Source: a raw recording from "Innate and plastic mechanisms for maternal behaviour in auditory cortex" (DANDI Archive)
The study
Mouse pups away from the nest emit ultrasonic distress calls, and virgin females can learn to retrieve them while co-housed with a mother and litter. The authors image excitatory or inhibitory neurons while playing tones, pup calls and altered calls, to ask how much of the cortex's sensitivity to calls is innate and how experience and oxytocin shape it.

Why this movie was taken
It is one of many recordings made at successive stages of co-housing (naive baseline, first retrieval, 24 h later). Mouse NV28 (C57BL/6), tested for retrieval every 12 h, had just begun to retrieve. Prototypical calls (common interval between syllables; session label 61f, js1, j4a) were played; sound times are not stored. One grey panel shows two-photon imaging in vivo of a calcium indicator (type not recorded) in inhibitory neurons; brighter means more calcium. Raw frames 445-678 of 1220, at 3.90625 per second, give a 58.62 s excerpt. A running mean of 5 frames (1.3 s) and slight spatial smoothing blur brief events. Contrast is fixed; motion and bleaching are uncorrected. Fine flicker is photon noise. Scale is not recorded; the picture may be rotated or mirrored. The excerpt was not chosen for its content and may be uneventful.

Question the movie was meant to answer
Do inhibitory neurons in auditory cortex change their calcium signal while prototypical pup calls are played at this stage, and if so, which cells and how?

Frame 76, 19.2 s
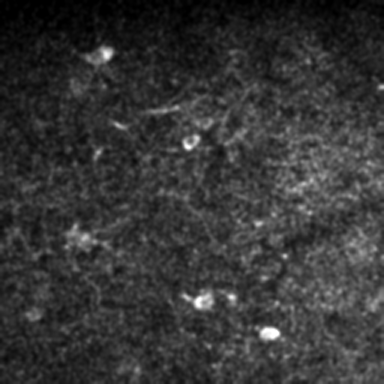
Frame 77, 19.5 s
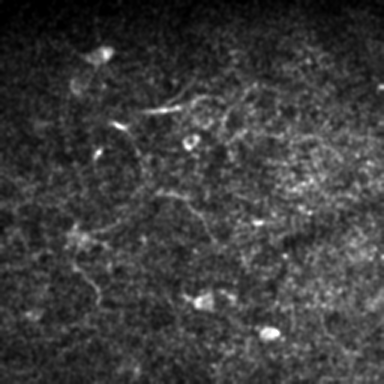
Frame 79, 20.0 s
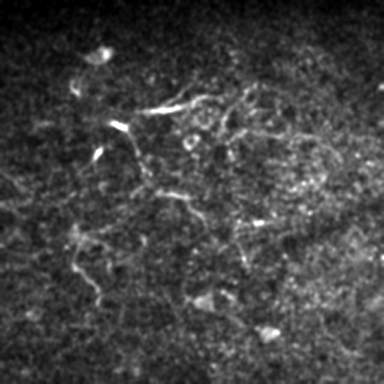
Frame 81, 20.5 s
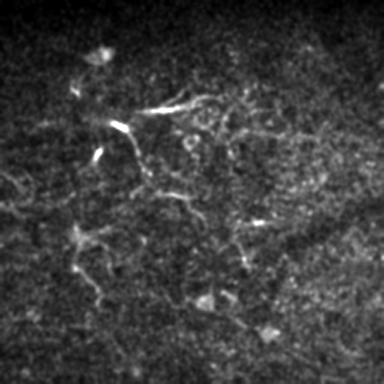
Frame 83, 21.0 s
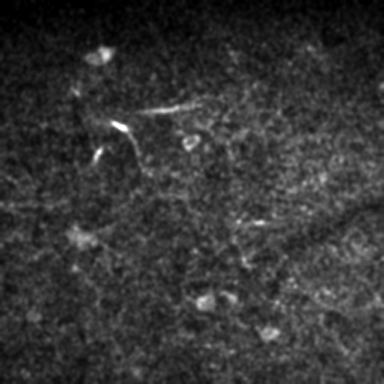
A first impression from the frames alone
Two kinds of neurite wave: thick segments join at 20–23 s but not at 43 or 55 s. Seen: in the 20 and 23 s waves the thick segments are among the brightest structures. At 42.7–43.5 s and 54.5–55.0 s neuropil near the vessel rises again and the beaded process above it is sharp, but the thick segments stay visible near their quiet level. They remain in the plane, so focus alone does not explain their silence. Inference: the waves recruit different sets of interneurons or inputs, so a single 'neuropil signal' would merge at least two sources. The notes compare only the first two waves.

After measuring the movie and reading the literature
Some nerve branches join only some waves
In one recording from a mouse's hearing cortex, three thick nerve-fibre segments, probably branches of one inhibitory cell whose body is out of view, lit up strongly in two activity waves at 20 and 23 seconds but stayed near their resting level in two smaller waves at 43 and 55 seconds, although they remained in focus.

Tests that would settle the larger claim cannot be run here: there is no z-stack to find the cell body, no sound or movement record, and no size-matched wave at fixed focus. What follows rests on one field in one mouse.

In this field of inhibitory neurons the tissue brightens in waves lasting a few seconds. The first reader noticed that thick neurite segments light up at 20 and 23 s but not at 43 and 55 s. That is correct: 3 of 3 segments rise by 139-199% in the early two and by -4 to +16% in the late two, while the beaded process rises 73-125% in all four and right-hand neuropil 31-75%. Proportional scaling would have given several hundred raw units late; +29 and +5 were seen. The segments keep their resting contrast and landmarks keep their shape, so focus, drift and clipping do not explain it. The running mean cannot silence one set of fibres beside another.

The segments probably belong to one neuron whose body is out of plane. They stay correlated after neuropil is removed (0.82-0.85), and do so in both other clips of the field; the pixels that follow them form a branching tree. A blur where they converge follows them better than nearly all random boxes in two of three clips, but not in the third. The soma is not seen, and the tree repeats only weakly across clips. Hence 65%.

The reader's inference of different sets of fibres gains some support: among 150 spots chosen without regard to the waves, 23 were early only, 12 late only and 4 both. But two kinds of wave is a step further. The late waves are half as large, and the segments join the largest wave in 3 of 3 clips, as a high threshold would predict; yet they also join some small waves and miss larger ones, as partly independent firing would predict. By a fixed rule they join 3 of 7, 2 of 9 and 2 of 12 waves. The 23 s response is largely carry-over from 20 s. Why this cell is silent is untested.

The practical inference stands for this clip: one neuropil trace mixes at least two sources. Branch-wide interneuron events in vivo (PMC6428725) and neuropil as the sum of many arbors (PMC6338468) are known. The source paper could not be opened, and its record does not mention this. A clean, ordinary observation: a new case of a known kind.

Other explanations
1. Size threshold or gain: the cell joins only when a wave is large, with no separate classes. For: the largest wave of each clip recruits the segments (3 of 3), and amplitudes correlate over 28 waves (Spearman 0.58); the silent waves (+98, +119) are about half the 20 s wave (+202). Against: a small wave (51.2 s, neuropil +58) brings +162 while the larger one at 55 s (+119) brings +7; in 822 a +89 wave brings +163; a pure threshold does not explain 12 late-only spots. About 45% as the main reason for the late silence.

2. Independent firing: many cells fire partly on their own, and this one happened not to fire at 43 and 55 s. This also explains early-only and late-only spots and the erratic small joins. About 40%.

3. Recurring wave classes with different inputs (arousal, movement, sound). Change maps: w1-w2 r 0.66, w4-w5 0.27, w1 with w4 or w5 0.12 and 0.08; w1 and w2 share one baseline and carry-over, which inflates their similarity, and small waves are noisier. About 15%.

Rivals 1-3 concern why the cell is silent; the next concern what it is or whether the effect is real.

4. Two or three cells, or a bundle, instead of one arbor: about 35%.

5. Focus, drift, saturation, bleaching or smoothing: under 3% for the main movie. Clipping lowers early peaks, so acts against the effect. Focus is a live problem for 826.

6. Locking to calls: cannot be tested, as sound times are not stored.

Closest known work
Nearest: PMC6428725, opened. In awake mouse CA1 interneurons, large calcium transients spread through dendritic branches in step with the soma, mainly in locomotion, with local ones at rest. Same: branch-wide synchronous events in interneuron dendrites in vivo. Differs: hippocampus, soma in plane, locomotion recorded, no comparison with neuropil waves. Left as new: only the example, an auditory-cortex arbor present in some population waves and near-silent in others.

PMC6338468, opened: striatal cholinergic neuropil is synchronous across the field and attributed to back-propagating spikes in many arbors. Differs: microendoscope, read as one collective signal.

PMC5519560, opened: V1 neuropil as an aggregate of axons and dendrites, with coherent stimulus-independent modulation. Differs: neuropil patches, not single arbors.

PMC8387235, opened: pup-retrieval study; the only passage returned for my search words was its citation of the source paper.

PMC10216262 and PMC6226614: abstract openings only; arousal and auditory-cortex somatostatin cells, and layer 1 NDNF interneurons.

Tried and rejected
Proportional scaling to neuropil: rejected. Focus loss, drift, repeated frames, saturation: rejected for the main movie. The 826 wave at 41 s as a size-matched negative: discounted for sharpness change. The blur as proof of a soma: holds against random boxes in 824 and 822, not in 826. Repeat of the tree outside the seed area: weak (r 0.18-0.21, against -0.13 to 0.08 for cross maps). A pure size threshold: contradicted by the small joins at 51.2 s in 824 and 2.8 s in 822.

Could processing have made it? The 5-frame running mean blurs timing and can merge events, but cannot make the segments silent while nearby fibres rise. The fixed excerpt (234 of 1220 raw frames) limits the count of waves, so 'two kinds' may be a sample of a continuum.

